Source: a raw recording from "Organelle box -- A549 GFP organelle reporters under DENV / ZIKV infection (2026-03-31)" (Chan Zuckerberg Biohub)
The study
Live human A549 lung adenocarcinoma cells, each well carrying one GFP-tagged organelle marker, were imaged in 3D every 6 h on a spinning-disk confocal in two uninfected wells, a Dengue-virus well and a Zika-virus well. The collection lets organelles and cell state be compared across these conditions; no dose is given.

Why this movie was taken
It is one field of uninfected control well B2, one of 17 control fields with this marker; nobody chose it for what it shows. Left: GFP-TOMM20 (mitochondrial outer membrane), maximum projection that may not span the cells' whole depth, reduced in size, gamma 0.7, fixed contrast; the brightest parts can saturate. Right: label-free phase of the same field, one plane, reconstructed from brightfield. There is no nuclear, membrane or infection channel. Scale 0.352 µm per pixel. Only 4 frames, at 0, 6, 12 and 18 h after the first; filming began a few hours after virus was added to the infected wells. Cells can move, divide or detach unseen between frames. Bleaching, drift and focus are uncorrected. Fields of one well may overlap and are not independent replicates.

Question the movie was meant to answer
Without virus, do the mitochondrial signal, cell shape and number of cells in the field change over 18 h, and if so how, as a baseline for the infected wells?

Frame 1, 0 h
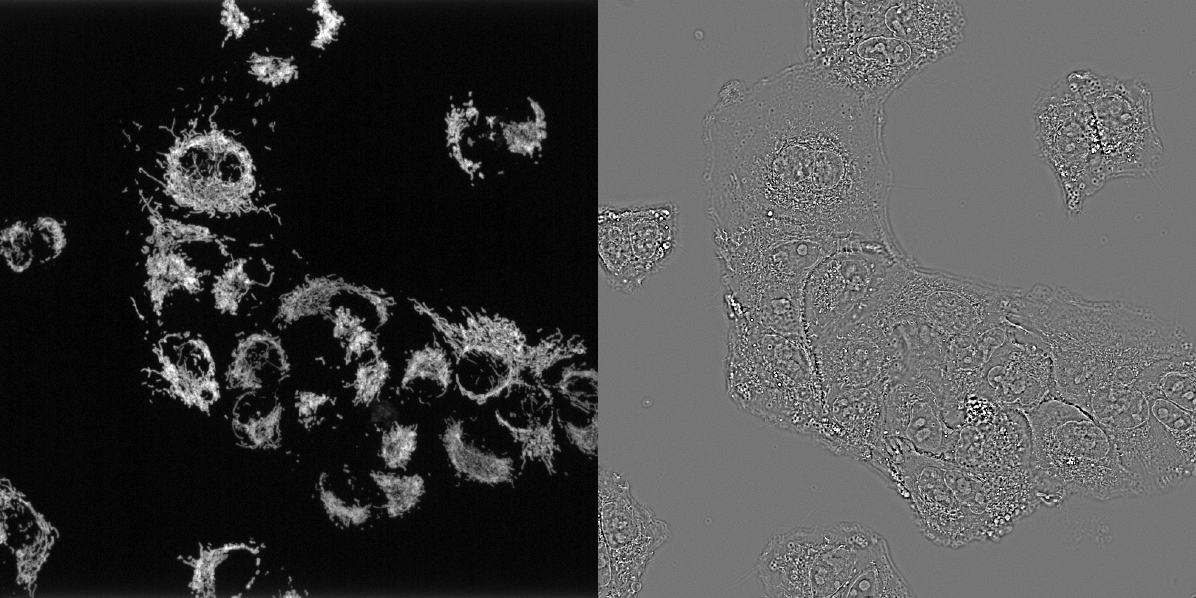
These A549 cells are epithelial lung carcinoma cells that spread on the substrate and grow as cohesive islands. TOMM20 belongs to the import complex of the mitochondrial outer membrane, so GFP-TOMM20 outlines where mitochondria lie and how they are shaped, but not their membrane potential or respiration. In cultured cells generally, mitochondria travel along microtubules and continually fuse and divide, and the balance sets network length. Dengue and Zika viruses are reported to alter this balance, so this uninfected field shows how far growth, crowding and time in culture shift it by themselves.

At the start, the cells look healthy and well attached. One branching island and several small clusters leave much substrate bare, so there is room to spread and divide. Most cells have flat margins and nuclei with distinct nucleoli, and none is clearly rounded for mitosis. Their mitochondria crowd around the nucleus as dense rings or one-sided caps, with threads and short separate pieces reaching into thin cytoplasm. One very large, flat cell encloses what look like two nuclei in a single mitochondrial ring, probably after failed cytokinesis or fusion. A clump of refractile granules within the island could be vacuoles or remains of a dying cell; one frame cannot decide.

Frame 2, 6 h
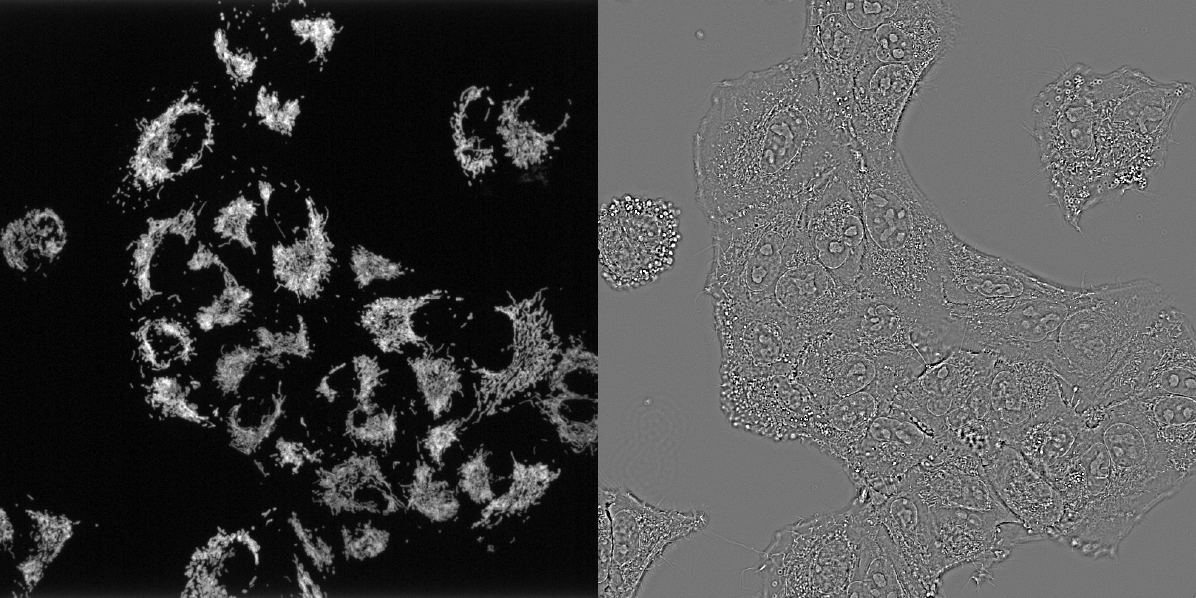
The island is expanding and closing ranks. Cells have advanced over bare substrate along its lower flank, where it now meets the cluster below, and along the inner curve, where it joins more broadly with the cells above. Cells now cover about 65% of the field, up from 54%, and countable nuclei rise from about 31 to 40. Division probably contributes, but no mitosis is caught and cells could have migrated in.

Mitochondria remain perinuclear, and the networks are not remodelled overall: across the field they are packed as densely around the nuclei as before, with no more free ends per length of thread. Individual cells do differ, since several hold small, interwoven patches while one nearby keeps a broad fan of long, aligned mitochondria; spread area and cell identity could explain this without a change in fission. The large flat cell apparently covers less area, and its ring is now oval and lopsided; it now appears to hold one oval nucleus with several nucleoli.

Outside the island, the small group beside it has drawn into a more rounded, granule-covered body, still with structured mitochondria. Stress or early death is possible but unproven, because cells in other uninfected fields carry the same granule-studded margins. Some granules remain within the island, making vacuoles somewhat likelier than loose remains.

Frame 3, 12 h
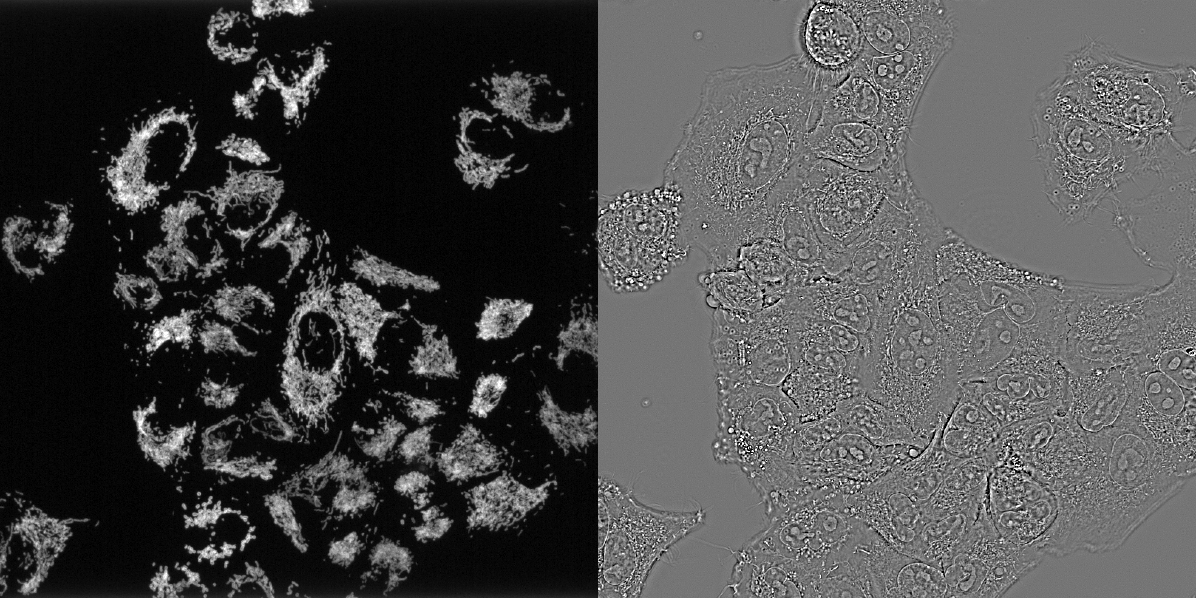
The island is still filling in, and division is now a better-supported contributor. At its upper end, one cell has rounded up with a sharp rim and fine fibres still tethering it to the substrate, while its mitochondria form an open ring. This is probably mitotic entry, although no chromosomes are visible. At the flank next to the granule-covered body, where flat cells lay at 6 h, two small cells now sit side by side, raised and blebbing, each with its own dim tangle of mitochondrial threads. They are probably sisters just after cytokinesis that have not yet respread; two cells retracting under stress would look similar. Countable nuclei reach about 50 and cells cover about 73% of the field, but migration may also have added cells. A thin sheet from a cell mostly outside the field has spread between the island and the neighbouring cluster.

Most cells keep threaded perinuclear networks, and one large cell has a long ring with a heavy cap at one pole. Near the lower margin, however, one flat cell holds bright, separate clumps, with roughly twice as many free ends per length of mitochondrion as in threaded cells, and its neighbour at the field edge looks similar. Local fragmentation or swelling therefore occurs without virus.

The granule-covered body has become less round and now touches the island while retaining mitochondrial threads, which makes imminent death less likely.

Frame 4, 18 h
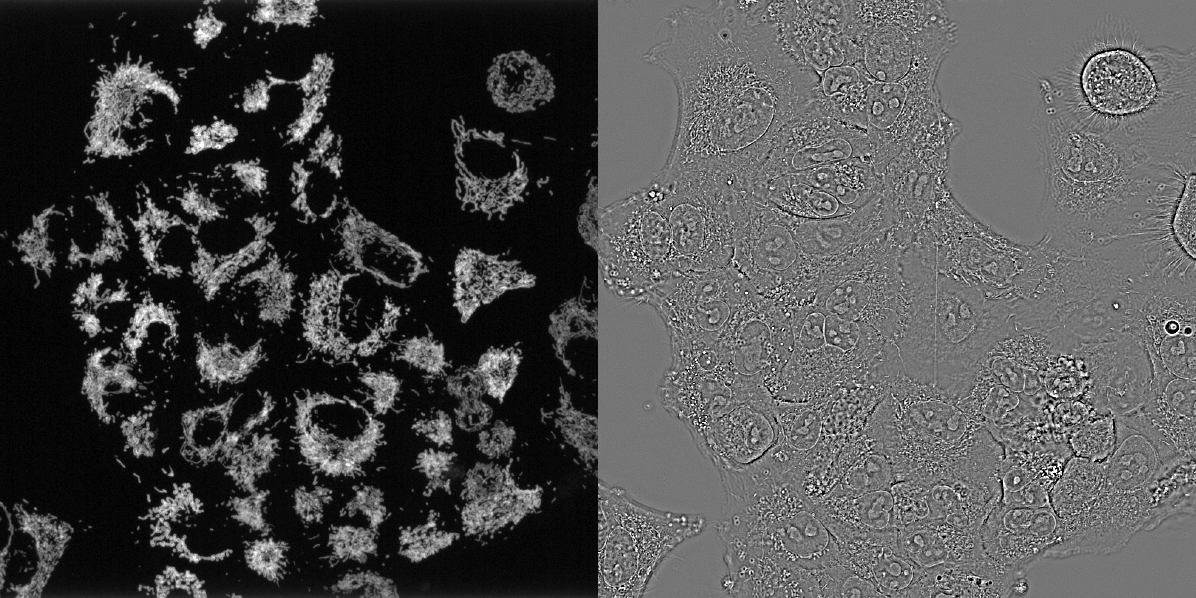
The uninfected population is still dividing and filling space; cells now cover about 83% of the field, with about 53 countable nuclei. Across the gap from the island, one of two flat neighbours has rounded up with a sharp rim and radiating retraction fibres, and its mitochondria have redistributed from a perinuclear patch into a dim, round shell with a clearer centre. This is probably mitosis, the centre perhaps being the space held by spindle and chromosomes. A cell at the field edge is also rounded with retraction fibres. The cell rounded at 12 h is gone from the island's upper end, where flat cells now lie, consistent with completed division, and the blebbing pair at the flank has been replaced by flat cells with clear nuclei, which favours respreading sisters over dying cells. No daughter can be assigned with certainty.

The granule-covered body has flattened into the island margin, with two nuclei and structured mitochondria there, so it was probably rearranging or recovering rather than dying. Within the lower part of the island, however, three small cells are now refractile, rounded and touching, with dim, rounded tangles of mitochondria. They resemble the 12 h pair, so recent division is possible, as are crowding and early death.

Most cells retain perinuclear threads and short pieces, with no field-wide fragmentation. One small island cell has bright, swollen-looking or ring-like mitochondria; a cell near that place already held a bright, lumpy mass at 12 h, so this may be persistent local swelling or stress. The baseline thus combines growth and crowding with marked cell-to-cell mitochondrial variation.

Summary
Uninfected A549 cells grow as cohesive epithelial islands, spreading and dividing while each cell rearranges its mitochondria. At 0 h, cells covered about 54% of the field and most mitochondria formed perinuclear rings, caps and threads. By 6 h, the island had met the lower cluster. At 12 h, one rounded cell with retraction fibres was probably entering mitosis, and two adjoining small, blebbing cells at the flank were probably newly divided sisters. At 18 h, flat cells occupied both places, and a cell across the gap was round with its mitochondria in a dim shell around a clearer centre, also probably in mitosis. Countable nuclei rose about 1.7-fold, which is what the 23.6 h doubling time reported for untreated A549 cells predicts for 18 h (PMC7781920). Division is therefore the likely main source of growth, although no daughters were traced and cells also entered from outside the field.

A granule-covered group beside the island at 6 h had joined it as flat cells by 18 h. Mitochondria became clumped or ring-like in a few cells at 12–18 h, and a few cells were small, rounded and refractile at 18 h, but most networks stayed threaded.

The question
Largely answered for this field. Cell number increases: eye counts of nuclei give about 31, 40, 50 and 53 at 0, 6, 12 and 18 h, uncertain by a few where cells overlap. Covered area rises from 54% to 65%, 73% and 83%, so each nucleus has only slightly less area (about 780 to 690 µm²); crowding is mild, with transient rounding at 12 and 18 h. Mitochondria grow with the cells: they fill 25% of the covered area at 0 h and 27% at 18 h, their mean GFP-TOMM20 signal falls by only about 4%, and neither their packing nor their free ends per thread length changes, although the same measure picks out the clumped cell. There is thus no field-wide compaction or fragmentation. Three other control fields, one from this well or two from the other, also fill in (by 15–19% of the field) with stable free ends and brightness within about 6%. A small drift in brightness cannot be read as biology, given saturation and uncorrected bleaching and focus.

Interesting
1. The granule-covered group flattened and kept structured mitochondria (6–18 h). A group in a control field of the other well likewise carried granules at 6–12 h and was flat by 18 h. Granularity is therefore probably a reversible edge state, and a poor marker of death or infection, though identity across 6 h gaps is not certain. Imaging every 10 minutes with caspase and membrane-integrity dyes would test this.

2. A flat cell near the lower margin held clumped mitochondria at 12 h, with a similar neighbour; a cell there at 18 h, possibly the same one, was still clumpy but less broken up. This could be fragmentation, swelling or damage that partly recovers. The altered shape is clear, but its cause is not. Membrane-potential dye, mitophagy reporters and higher-resolution imaging of tracked cells would separate these.

3. The very large cell apparently had two nuclei at 0 h but appears to have one large nucleus with several nucleoli from 6 h on. Overlapping lobes, a different focal plane, unseen division or mistaken identity could explain this; polyploidy is a guess. A live DNA dye with a membrane marker, frequent imaging and DNA-content measurement would test it.

